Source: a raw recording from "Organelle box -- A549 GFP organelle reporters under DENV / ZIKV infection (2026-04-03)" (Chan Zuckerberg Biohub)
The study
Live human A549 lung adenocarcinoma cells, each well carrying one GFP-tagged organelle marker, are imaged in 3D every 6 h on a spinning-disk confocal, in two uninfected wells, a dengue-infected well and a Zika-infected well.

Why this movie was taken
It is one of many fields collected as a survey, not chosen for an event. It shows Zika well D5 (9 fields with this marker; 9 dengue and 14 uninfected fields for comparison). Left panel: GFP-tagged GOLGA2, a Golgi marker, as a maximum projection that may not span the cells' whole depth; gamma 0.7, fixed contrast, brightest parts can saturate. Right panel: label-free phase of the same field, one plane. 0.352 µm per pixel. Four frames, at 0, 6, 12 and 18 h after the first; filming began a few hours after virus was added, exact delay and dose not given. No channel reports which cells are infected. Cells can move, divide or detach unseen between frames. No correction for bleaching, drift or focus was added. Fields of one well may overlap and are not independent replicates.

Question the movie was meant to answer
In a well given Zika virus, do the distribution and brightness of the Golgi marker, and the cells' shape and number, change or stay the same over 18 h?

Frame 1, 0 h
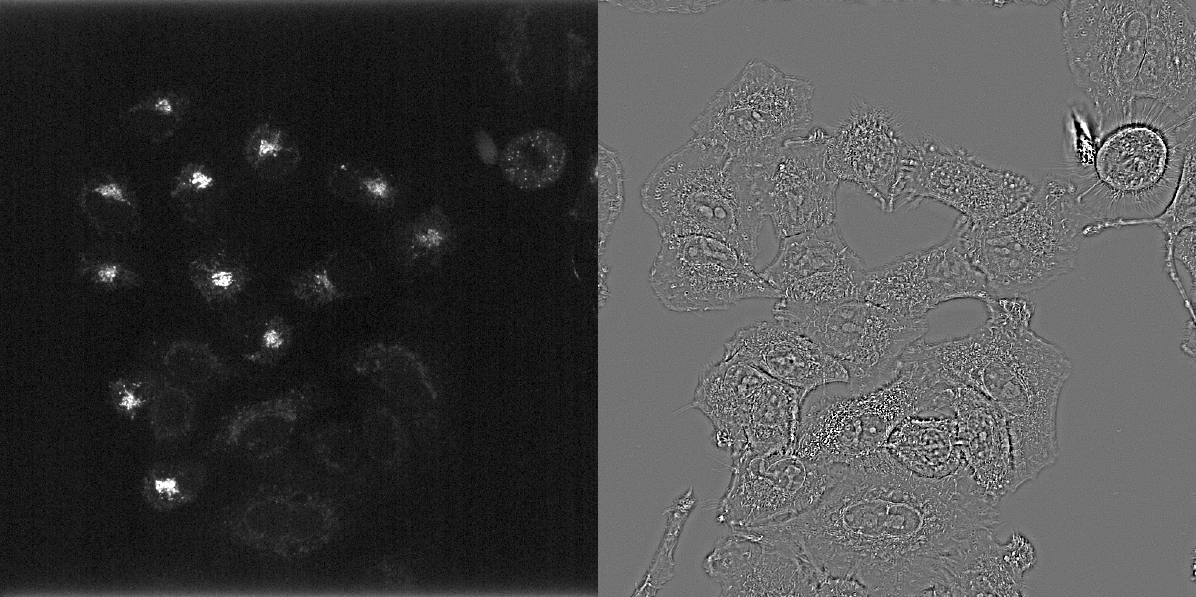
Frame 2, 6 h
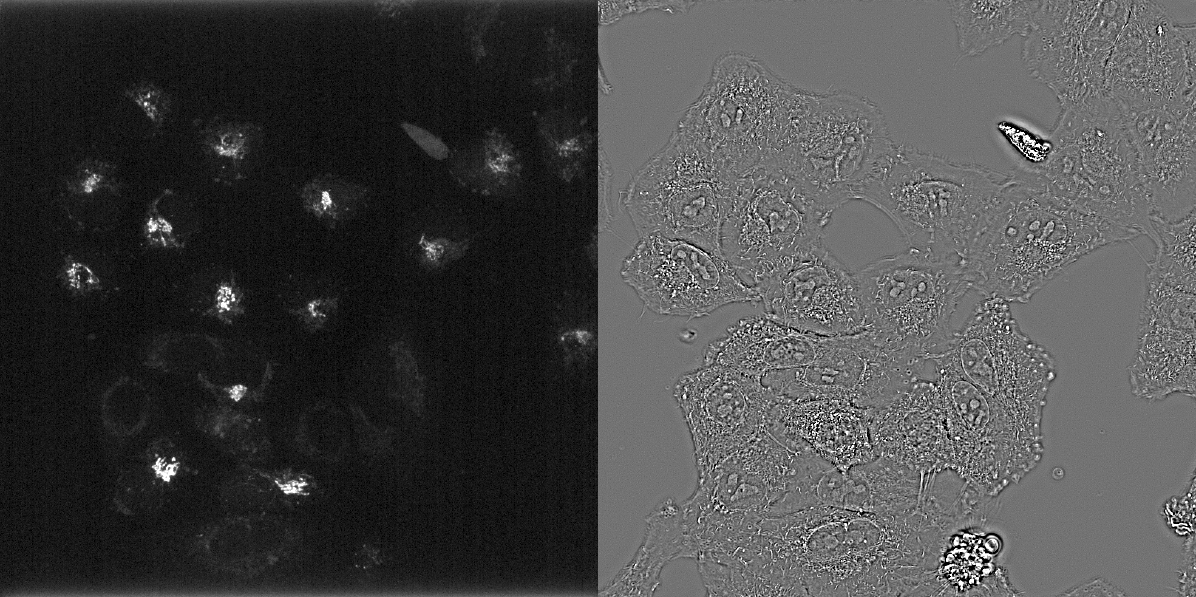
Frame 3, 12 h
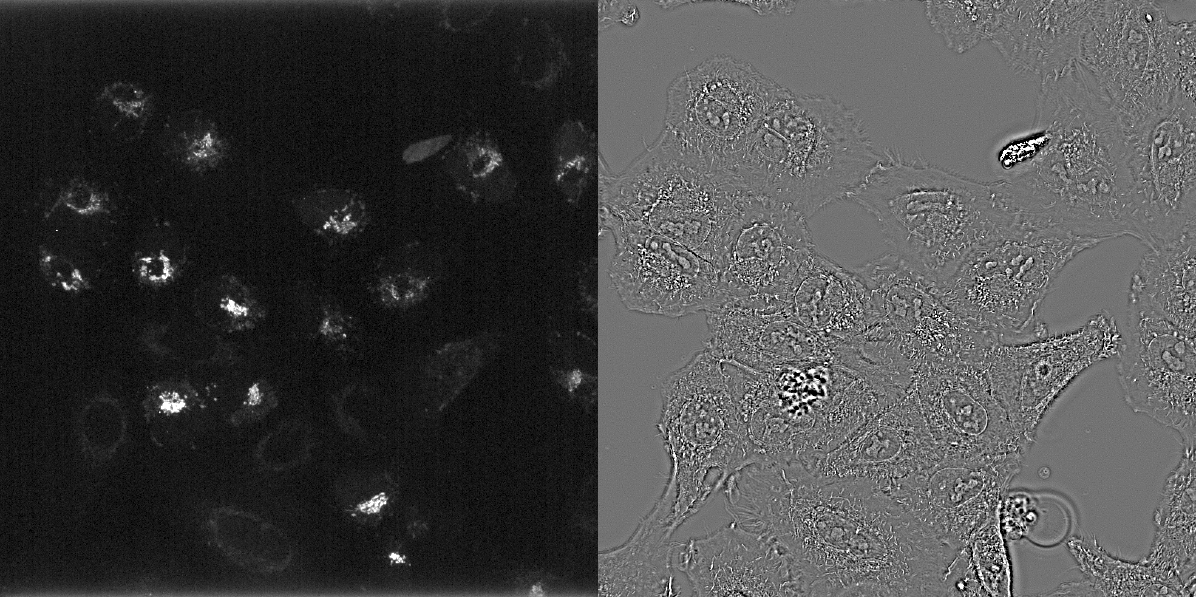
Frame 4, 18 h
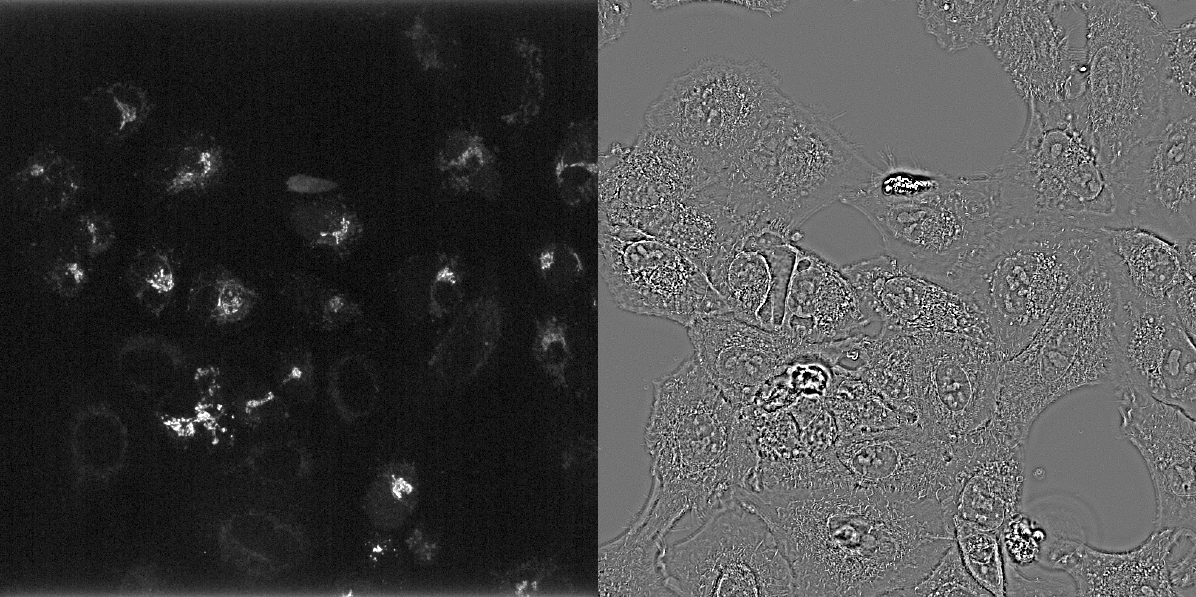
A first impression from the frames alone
Bright GOLGA2 becomes a multi-lobed, branched and punctate mass next to a condensed cell. Seen: at 12 h two separate compact Golgi lie here, with a few stray puncta between them and the condensed body close by. At 18 h the left one has given way to several bright lobes, short branches and separate puncta, spread far wider than any other Golgi in the field and still very bright. Inference: this could be fragmentation in one stressed or infected cell, several Golgi of crowded or fused cells overlapping in projection, a post-mitotic Golgi not yet joined, or tagged Golgi remnants taken up from the dying neighbour. The retained brightness argues against simple loss of GOLGA2 from membranes. It is the largest Golgi change in the movie and is tied in place to cell death.

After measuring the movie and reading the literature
Spread Golgi probably belongs to two touching cells
In 1 of 6 fields examined, a large branched patch of Golgi marker appears at 18 h beside a condensed body; it splits almost equally across a visible line between two small touching cells, so it is more likely two Golgi after an unseen cell division than one Golgi shattered by Zika virus, though one of the two is unusually scattered.

What cannot be tested comes first: the stack, a membrane marker, finer timing and an infection stain are all missing, so cell membership, division and cause are inferred. There is one event in six movies.

The change is real. At 12 h two compact Golgi lie beside a condensed body. At 18 h the left one has given way to a 26 µm mass in nine pieces, the brightest by sum and third longest of 491 objects. Frame shift is under 3 pixels, and clipping does not create the shape.

It is probably not one Golgi. Phase shows two small granular cells pressed together here. Signal divides 202 against 226 at their interface, with 3.6 units on the line itself. A search blind to phase found nearly the same division, and it is the deepest among the 45 largest objects. Maximum projection alone can merge Golgi of two touching or stacked cells into one apparent mass, so the extraordinary spread may be made by the projection.

Division is the likeliest origin, about 55%. One large nucleus beside one Golgi is replaced by two small cells whose phase texture resembles three post-mitotic pairs. The Golgi is known to disperse in mitosis and to be rebuilt in each daughter (PMC8215223).

Several measurements go against an ordinary division. The reference pairs are dimmer and split less equally. No mitotic figure and no clear daughter nuclei are visible. The left lobe is ordinary, but the right is 17.0 µm long in seven pieces, longer than 192 of 193 uninfected objects. Gapped, multi-piece Golgi occur in 20 of 199 objects in the Zika and dengue movies and 0 of 133 in the uninfected ones, which favours some fragmentation in infected wells. That difference is uneven, with 0 of 72 in one Zika field, and rests on one well per virus; it does not show a viral effect. Zika and dengue are reported to spread this marker diffusely in other cell lines (PMC8648732), which is not the pattern here.

The link to death is adjacency only. The faint puncta over the condensed body are probably its own remnants; they hold 23 units against 432, and similar bodies with puncta occur in other Zika fields. Uptake by a neighbour has little support.

The reader's observation stands; of the explanations offered, overlapping or post-mitotic Golgi are favoured and fragmentation of the right-hand Golgi remains open. The record reports nothing on it. I score it low.

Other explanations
1. Two unrelated neighbours touching or overlapping in projection, about 18%. For: two cells are seen. Against: one bright Golgi before; the large nucleus disappeared; near-equal parts.
2. One cell's Golgi fragmented, with infection or stress as possible cause, about 20%. For: Zika well; granular cells; gapped Golgi 20 of 199 objects in Zika and dengue movies against 0 of 133 in uninfected ones. Against: the phase interface; ZIKV_7 has 0 of 72; fields of one well are not independent; no infection reporter. Fragmentation limited to the right-hand cell can coexist with division or overlap; I give that about 30% separately.
3. One binucleate or fused cell, about 4%. A dengue-well binucleate cell has a 27 µm Golgi at 0 h. Against: interface and gap.
4. Uptake of remnants from the dying cell, about 2%. Sum over the body is 23 against 432 in the mass.
5. Drift or clipping artefact, under 1%.

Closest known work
Nearest opened: PMC8215223 (passages). Same: the Golgi is dispersed in mitosis and rebuilt as a full Golgi in each daughter. Differs: its cells shown are fixed, synchronised HeLa; here the division was not seen. Nothing is left as new under this reading.
PMC8648732 (opened, passages). Same: GM130 (GOLGA2) changes under dengue and Zika. Differs: diffuse expansion in infected BHK-21, Vero and mosquito cells, not a bright lobed mass. Left as new, if fragmentation were proved: bright discrete fragments in live A549 cells.
PMC10941482 and PMC7925091 (search openings only): Golgi unlinking in G2; Golgi fragmentation by hepatitis C virus.

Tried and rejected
- Drift for 0-6 h and 6-12 h failed (implausible shifts over 120 px) and was not used.
- First size ranking was filled by the bright bottom edge of frames; repeated without edges.
- Gain in GOLGA2 not claimed: clipping and unknown projection depth.
- My first statement that both lobes are ordinary in size (12-15 µm, read from contours) was wrong for the right lobe, measured at 17.0 µm.
- Gap index as proof of two cells rejected: smaller objects can reach it, and it was not validated on Golgi of known cell membership.
- Second division of the right-hand Golgi (98 to 61 + 45) not claimed; a cell may have moved in.
- Fragmentation as a Zika effect not claimed: 16 of 160 objects in three Zika fields of one well, uneven (5/41, 11/47, 0/72).
- Condensed or highly granular bodies with puncta are common in the Zika fields and not specific to this event; the list behind this (30 detections) also includes a repeated needle-like object and granular cells, so it is not a death count.

